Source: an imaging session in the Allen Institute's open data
# Two somatostatin-line cells follow arousal until a film switches them off

Somatostatin (Sst) interneurons in the visual cortex are usually described as cells that respond when much of the visual field is stimulated. Twenty of the 23 cells recorded in this mouse fit that description. They were nearly silent in front of a grey screen and responded to pictures and to a film.

Two cells did the reverse. On a grey screen they produced large bursts with almost every quick widening of the pupil. Flashed pictures interrupted them. When a continuous film began they stopped within about two seconds and stayed almost completely silent for five minutes, although the pupil went on widening and narrowing. One genetic label thus covered two opposite kinds of activity.

The ordinary cells held a surprise too. Their average response changed little over an hour, but the pictures that drove them did change. They were sensitive to where the eye pointed, yet gaze explained little of that slow shift.

## The circuit and the experiment

From other work, Sst cells in the upper cortical layers collect excitation from nearby pyramidal neurons and return inhibition mainly to their dendrites. They also inhibit, and are inhibited by, interneurons containing vasoactive intestinal peptide (VIP). High contrast favours Sst cells, whereas VIP cells prefer low contrast and tend to be suppressed by strong stimuli (Millman et al., 2020, eLife).

This session, from the Allen Institute's Visual Behavior project, followed Sst-line cells in the primary visual cortex of a 127-day-old male mouse. Twelve lay 158 µm below the surface and eleven at 225 µm, both within layer 2/3. The calcium indicator GCaMP6f reported their activity 5.6 times a second. Activity is given as ΔF/F, the percentage rise in fluorescence above a cell's resting level.

The mouse had been trained to lick when a repeating picture changed. On this day the spout was withdrawn and it only watched. The eight pictures had appeared in just one earlier session. After five minutes of grey screen, pictures flashed for an hour, each for 250 ms with 500 ms of grey between. One picture repeated for a series typically lasting nine seconds, then gave way to another. There were 352 such changes, and 175 flashes were omitted. Five more minutes of grey and ten showings of a 30-second film ended the session. The mouse ran for only 10% of the picture hour, so this is mostly a portrait of quiet wakefulness.

## 1. On a grey screen, two cells burst as the pupil widens

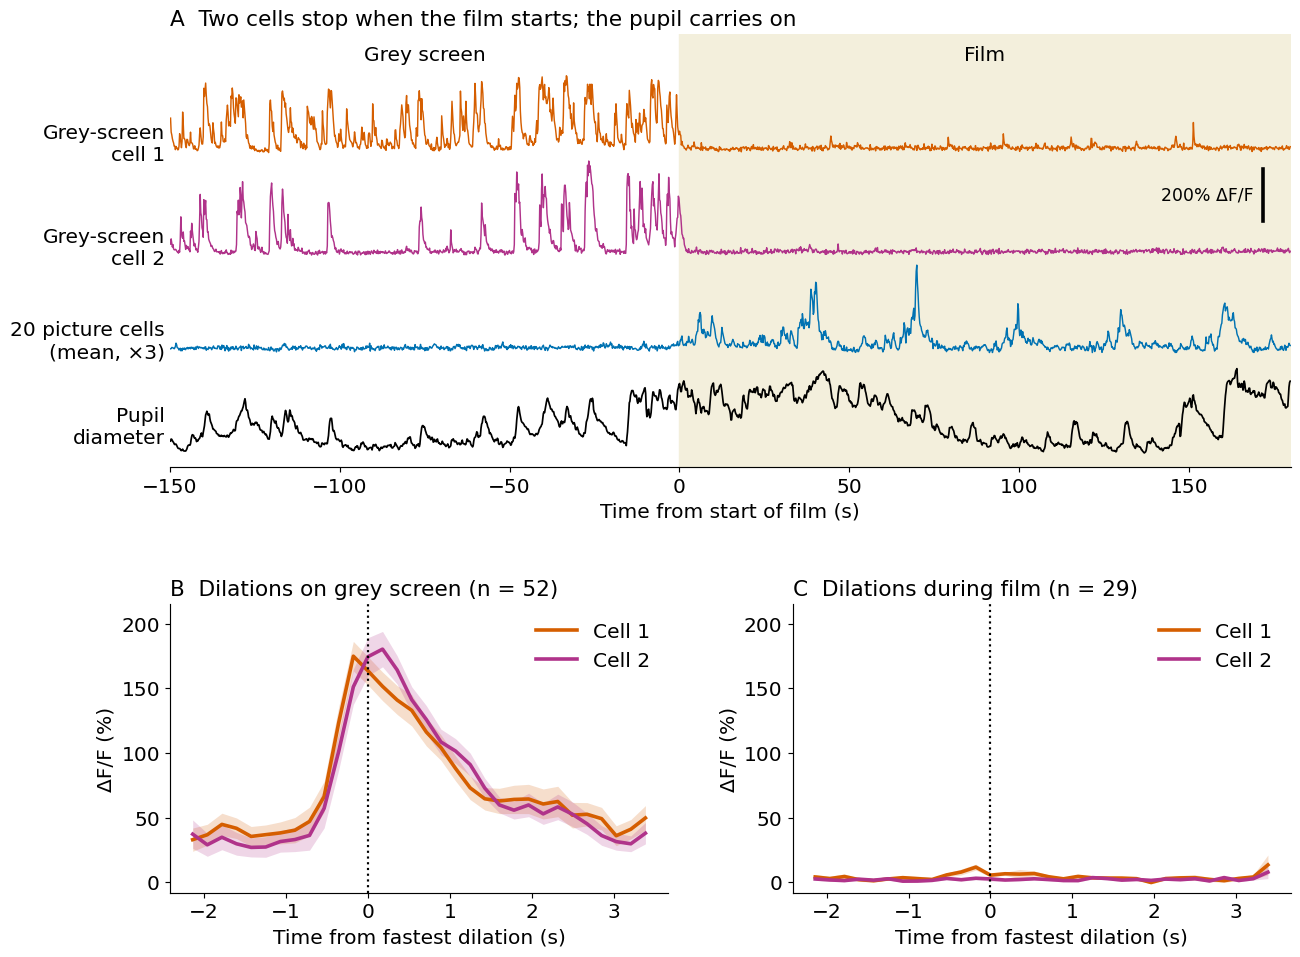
*A: the passage from grey screen to film. B and C: mean activity of the two cells around quick pupil dilations while the mouse stood still. Shading is the standard error.*

The two "grey-screen cells" both lay in the shallower plane. They spent 42% and 40% of the grey periods in an active state, meaning above 50% ΔF/F, and their largest bursts exceeded 250%. The twenty "picture cells" reached that state for about 0.1% of the same time on average, against 4% among the flashes and 8% in the film.

The bursts followed the animal's internal state. Of 52 quick pupil dilations on the grey screen, all with the mouse standing still, one cell was active during 49 and the other during all 52, against about 60% of randomly chosen seconds. Their signal roughly tripled, beginning about half a second before the pupil was widening fastest. Each cell's activity correlated with the speed of dilation at about 0.25 in the first grey period and 0.5 in the second, against a chance limit near 0.12.

The two cells lay on nearly opposite sides of the imaged field, yet they often burst together. Their correlation was 0.68 in the second grey period, against a median of 0.04 between picture cells. It was only 0.30 in the first, so they are not locked to each other. Brief running in that period raised their activity a further two- to threefold.

A shared arousal input is the probable source. In other mice, quick dilations go with brief activity in noradrenergic axons in the cortex, and longer ones with cholinergic activity (Reimer et al., 2016, Nature Communications). Either could contribute, since these cells followed the pupil's size about as closely as its speed. So could movement signals: dilations tended to begin with a tiny jolt of the brain, as if the mouse had fidgeted. An optical artefact is unlikely, because neighbouring cells lacked the bursts and similar jolts during the film did not produce them.

## 2. The film silences them even when the mouse is aroused

During the film the two cells were active for just 0.7% and 0.2% of the time. Their mean signal, 66% and 70% over the two grey periods, was only 4% and 3%, about the level of the noise.

The mouse had not become drowsy. Its pupil averaged 15% wider than in the preceding grey period, although changes in light may contribute, and it made 29 more quick dilations while standing still. One cell joined one of these, and the other joined none. With the pupil wide and the mouse still, the cells were active about 65% of the time in the first grey period, 90% in the second and less than 1% in the film. Nor had they been lost from view, since both produced a clear burst in the film's last seconds.

The picture cells responded strongly to the film. In 18 of 20, its best moment exceeded the response to the best flashed picture, typically four- to fivefold, although sustained stimulation also gives calcium longer to accumulate. Seventeen peaked between seconds 5 and 13 of the clip.

Two observations argue against these picture cells being what silences the other two. Between seconds 18 and 23 of the film all but two picture cells fell back to about their grey-screen level, and the grey-screen cells stayed silent all the same. And during the flashes, a stronger response from the picture cells did not predict a deeper dip. The suppression more probably comes from unrecorded inhibitory neurons, possibly including other Sst cells, or from the withdrawal of an excitatory input. The arousal input may still arrive, with the cells held too far below firing threshold to show it.

## 3. An omitted picture releases the same two cells

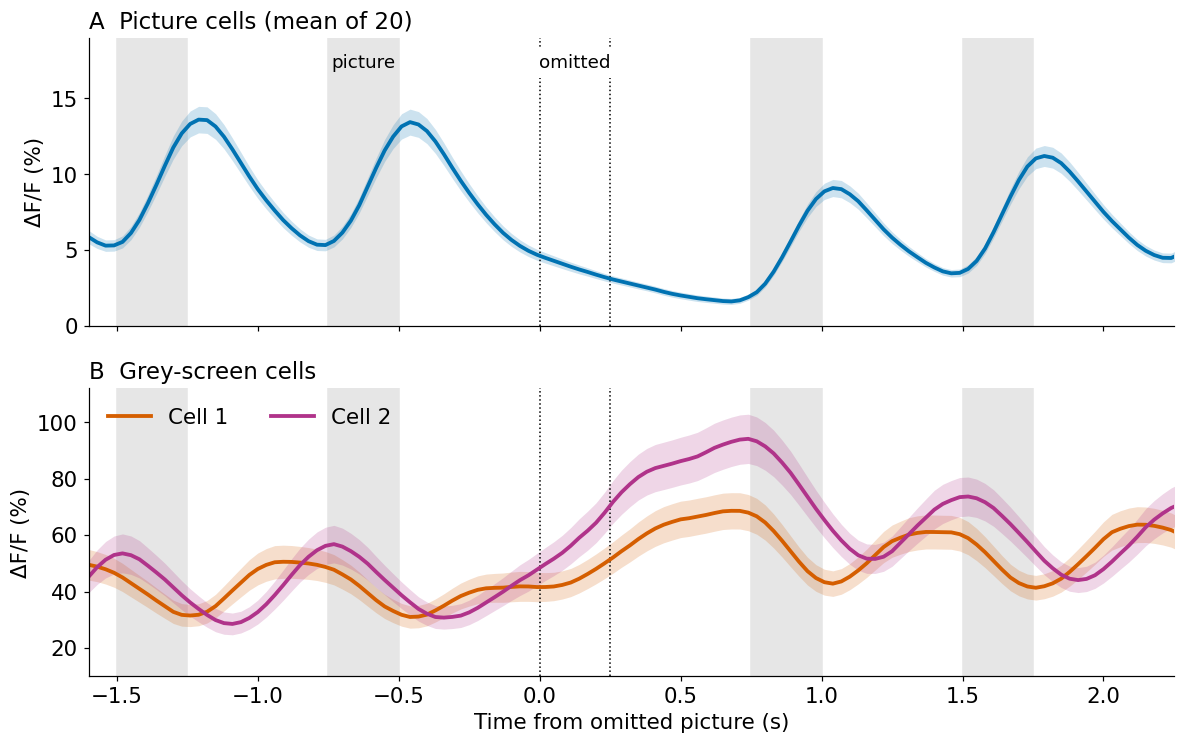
*Mean activity around 155 isolated omissions. Grey bars mark pictures and dotted lines the missing one. Note the different vertical scales.*

During the flashes the two groups took turns. The picture cells peaked about 280 ms after picture onset. The grey-screen cells reached their lowest points at about 280 and 410 ms, having lost roughly half their signal, and recovered in the gap. These short gaps were enough to let arousal through: each cell was active during about 80% of that hour's 478 quick dilations, against about half of randomly chosen seconds.

When a picture was omitted, none of the twenty picture cells responded. The grey-screen cells kept climbing. They averaged 62% and 85% ΔF/F in the half-second before the next flash, against 37% in the same part of an ordinary cycle.

This looks like a signal that an expected event has failed to happen, but a simpler account suffices. By the end of an omission in the still mouse, the cells stood at 70% and 79%. On a long grey screen at the same pupil size, both averaged 82%. Release from suppression could explain this return, which did not overshoot, with no need for prediction.

One picture, here called picture 7, doubled both cells' average activity relative to the other seven (83% against 38%, and 82% against 42%). The effect built up over three or four flashes, although each flash still caused a dip. It brought the cells only to about their grey-screen level, so weaker suppression could explain it as well as added drive. Another picture raised one cell's activity and more than halved the other's, so their visual inputs differ.

A twenty-third cell, also shallow, fell between the groups. It was active for 23% of the first grey period but under 2% of the second, was nearly silent in the film, and did not follow dilations. Among the flashes it responded almost only to picture 7.

Activity between flashes and during omissions is well known in this task, but as a property of VIP cells viewing familiar pictures (Garrett et al., 2020, eLife). Suppression by visual stimuli is also typical of the Sncg class of interneurons, whereas Sst cells are mostly excited (Bugeon et al., 2022, Nature). The grey-screen cells could be an uncommon Sst type, or other interneurons caught by the genetic label, though this line's documented strays are fast-spiking parvalbumin cells (Hu et al., 2013, Frontiers in Neural Circuits). Activity alone cannot settle their identity.

## 4. The picture cells are selective, and arousal only adjusts them

All twenty picture cells responded to the flashes and distinguished among the pictures. The typical cell's fluorescence rose by 21% for its best picture, and only two or three of the eight gave more than half that response. On trials not used to choose it, the best picture evoked a median 2.7 times the average response to the others. Twelve cells preferred one of just two pictures, which drove the population about four times as strongly as the weakest one did.

Together the twenty cells identified the picture on 57% of single held-out flashes, where chance is 12.5%. Their selectivity was essentially unchanged when the glow of surrounding fibres was subtracted. The inhibition they supply presumably depends on the scene, perhaps because each pools a limited set of nearby pyramidal cells that view the same part of it.

Arousal modulated these responses modestly. They were a median 30% larger when the pupil was widening than when it was narrowing, with 18 of 20 cells changing in that direction. Pupil size itself had no consistent effect. Running added about 30%, with 16 cells increasing. So arousal strengthens picture cells when there is something to see, and drives grey-screen cells most when there is not. In other mice, running boosts Sst cells during visual stimulation but has little effect in darkness (Pakan et al., 2016, eLife). It usually excites them on a grey screen too (Dipoppa et al., 2018, Neuron), where these picture cells gained only about 1% ΔF/F.

## 5. Early cells tend to fade with repetition, and late cells to grow

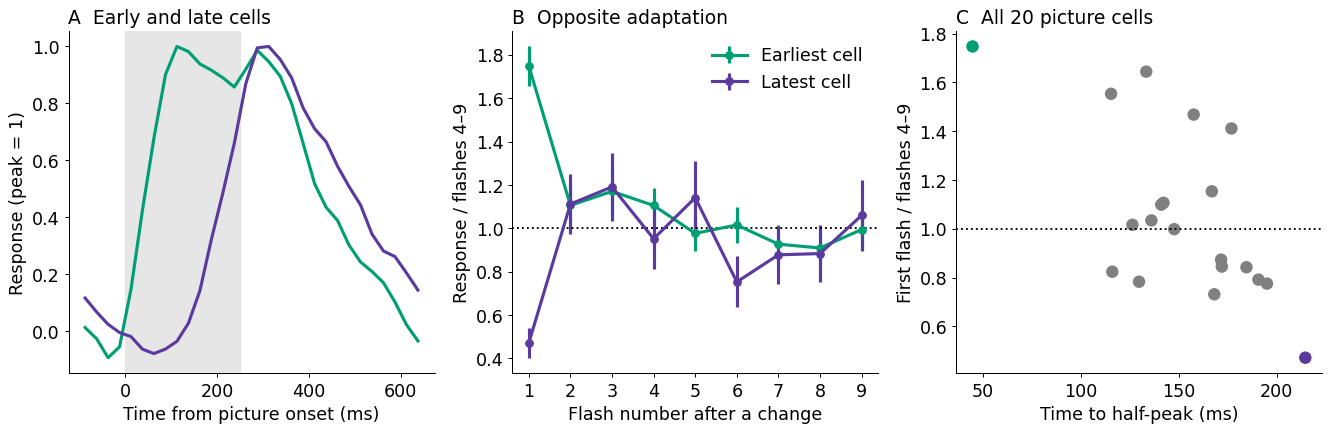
*A and B: the two extremes among the picture cells. C: all twenty. Values above 1 mean that a newly changed picture evokes more than its later repeats.*

The picture cells reached half their peak a median of about 150 ms after picture onset. One did so at about 45 ms and the others between 115 and 215 ms. The order was reproducible between separate halves of the trials (rank correlation 0.90), and the two depths did not differ reliably. Absolute times are uncertain by some tens of milliseconds, and about 30 ms of the spread probably arises because the microscope scans different cells at different moments.

The population showed no clear preference for a change of picture. In the median cell, the first flash of a preferred picture evoked 1.01 times the response to flashes four to nine. Allowing for calcium left from the previous flash gives 0.84, and inferred firing gives 1.2, so even the direction is uncertain.

Individual cells were clearer. Three faded, with first responses 1.55 to 1.75 times their later ones. Three grew, starting at only 0.47 to 0.79 of their later level, and nine did so after allowing for leftover calcium. In the two extreme cells, most of the adjustment was complete by the second flash.

The three fading cells were all early (45 to 133 ms), and the three clearest growing cells were all late (168 to 215 ms). Across all twenty, the rank correlation between timing and the first-flash ratio was −0.54. It weakened to −0.42, short of significance, after allowing for leftover calcium. With all eight pictures included it was about −0.8, and survived both that allowance and removal of the two extreme cells.

Both fading and growing responses are known among Sst cells viewing sustained stimuli (Heintz et al., 2022, Nature Communications). Synapses from pyramidal cells onto Sst cells also tend to strengthen during a train of spikes, which could make a cell both slow to start and stronger on repetition. The earliest cell might be one of this line's fast-spiking strays. Both explanations are conjecture. The likely consequence is that the balance of inhibition shifts between cells as a scene persists.

## 6. The total response changes little in an hour while preferences shift

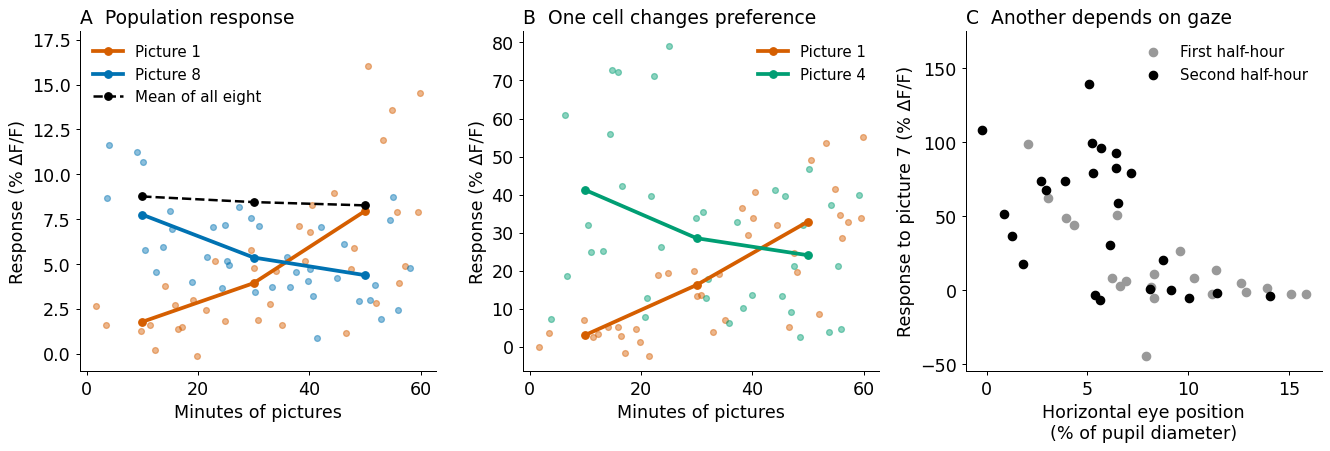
*Each dot is one series of repeats of a picture. Lines join 20-minute means. A and B use only periods when the mouse was still. A averages the twenty picture cells, B is a selected example, and C shows the in-between cell.*

With the mouse still, the picture cells' mean response across all pictures was 8.8%, 8.5% and 8.3% in successive 20-minute periods, although the median cell lost about a sixth of its response. Meanwhile the response to picture 1 rose fourfold, from 1.8% to 7.9%, with 15 of the 20 cells increasing. Responses to two other pictures fell by more than 40%. In one cell, picture 1 went from 3% to 33% and overtook the former favourite, which fell from 41% to 24%.

Tuning remained recognisable, but changed more than noise would explain. A cell's profile across the eight pictures correlated at a median 0.81 between the first and second halves, against 0.95 for random halves. Only 9 of 20 cells kept the same best picture, where 14 would be expected. A readout built on the first 20 minutes identified 55% of held-out flashes from that period, but only 39% in the last 20 minutes. One built on the last period showed the mirror image, 62% and 40%, so the code had changed without becoming poorer.

Bleaching, drifting focus or a general loss of alertness should not raise one response and lower another in the same cell. Sst cells are known to respond more to a stimulus as it becomes familiar over days (Hayden et al., 2021, Journal of Neuroscience). No such overall growth appeared within this hour.

## 7. Gaze shapes the responses but explains little of the shift

The mouse's eye wandered from moment to moment and crept sideways over the hour, moving the pictures across the retina. Eye position predicted about 10% of the variation between series of the same picture, on held-out data, compared with 1% for pupil size. It contributed significantly in 16 of the 20 picture cells.

The in-between cell is the clearest case. Its response to picture 7 roughly quadrupled over the hour, which looks like learning. But it responded with 59% ΔF/F when the eye lay to one side of a particular position and only 5% when it lay to the other. This dependence held in both half-hours, and the eye's drift towards the favourable side accounts for about half the growth. Presumably some feature of the picture was moving in and out of the cell's receptive field.

In the picture cells, however, the slow, picture-specific trends kept about nine-tenths of their size after allowing for eye position. The fourfold growth for picture 1 remained when horizontal gaze was restricted to a narrow range. Eye position, pupil size and a slow change common to all pictures together predicted 13% of the variation between series. Letting each picture have its own trend doubled this to 26%.

The shift could be plasticity in the pyramidal inputs as the pictures become familiar. It could also reflect unmeasured changes in the eye or in behaviour, which is known to contribute to apparent drift in visual cortex (Sadeh and Clopath, 2022, eLife).

## How far this reaches

These are 23 cells in one mouse on one day, grouped after seeing their activity. Two cells show that a behaviour exists, not how common it is. Two picture cells lay one above the other, with imperfectly separated signals. Silence in a calcium signal can hide a low rate of spiking, and the film came in a single block at the end.

Within those limits, the contrast is large. Most Sst-line cells here were strongly active only when there was something to see. Two were most reliably active when the animal roused in front of a blank screen. If they inhibit dendrites as other Sst cells do, they might restrain the cortex when arousal arrives without a scene, and step aside when there is one to process. Testing that guess would require identifying these cells and their targets.

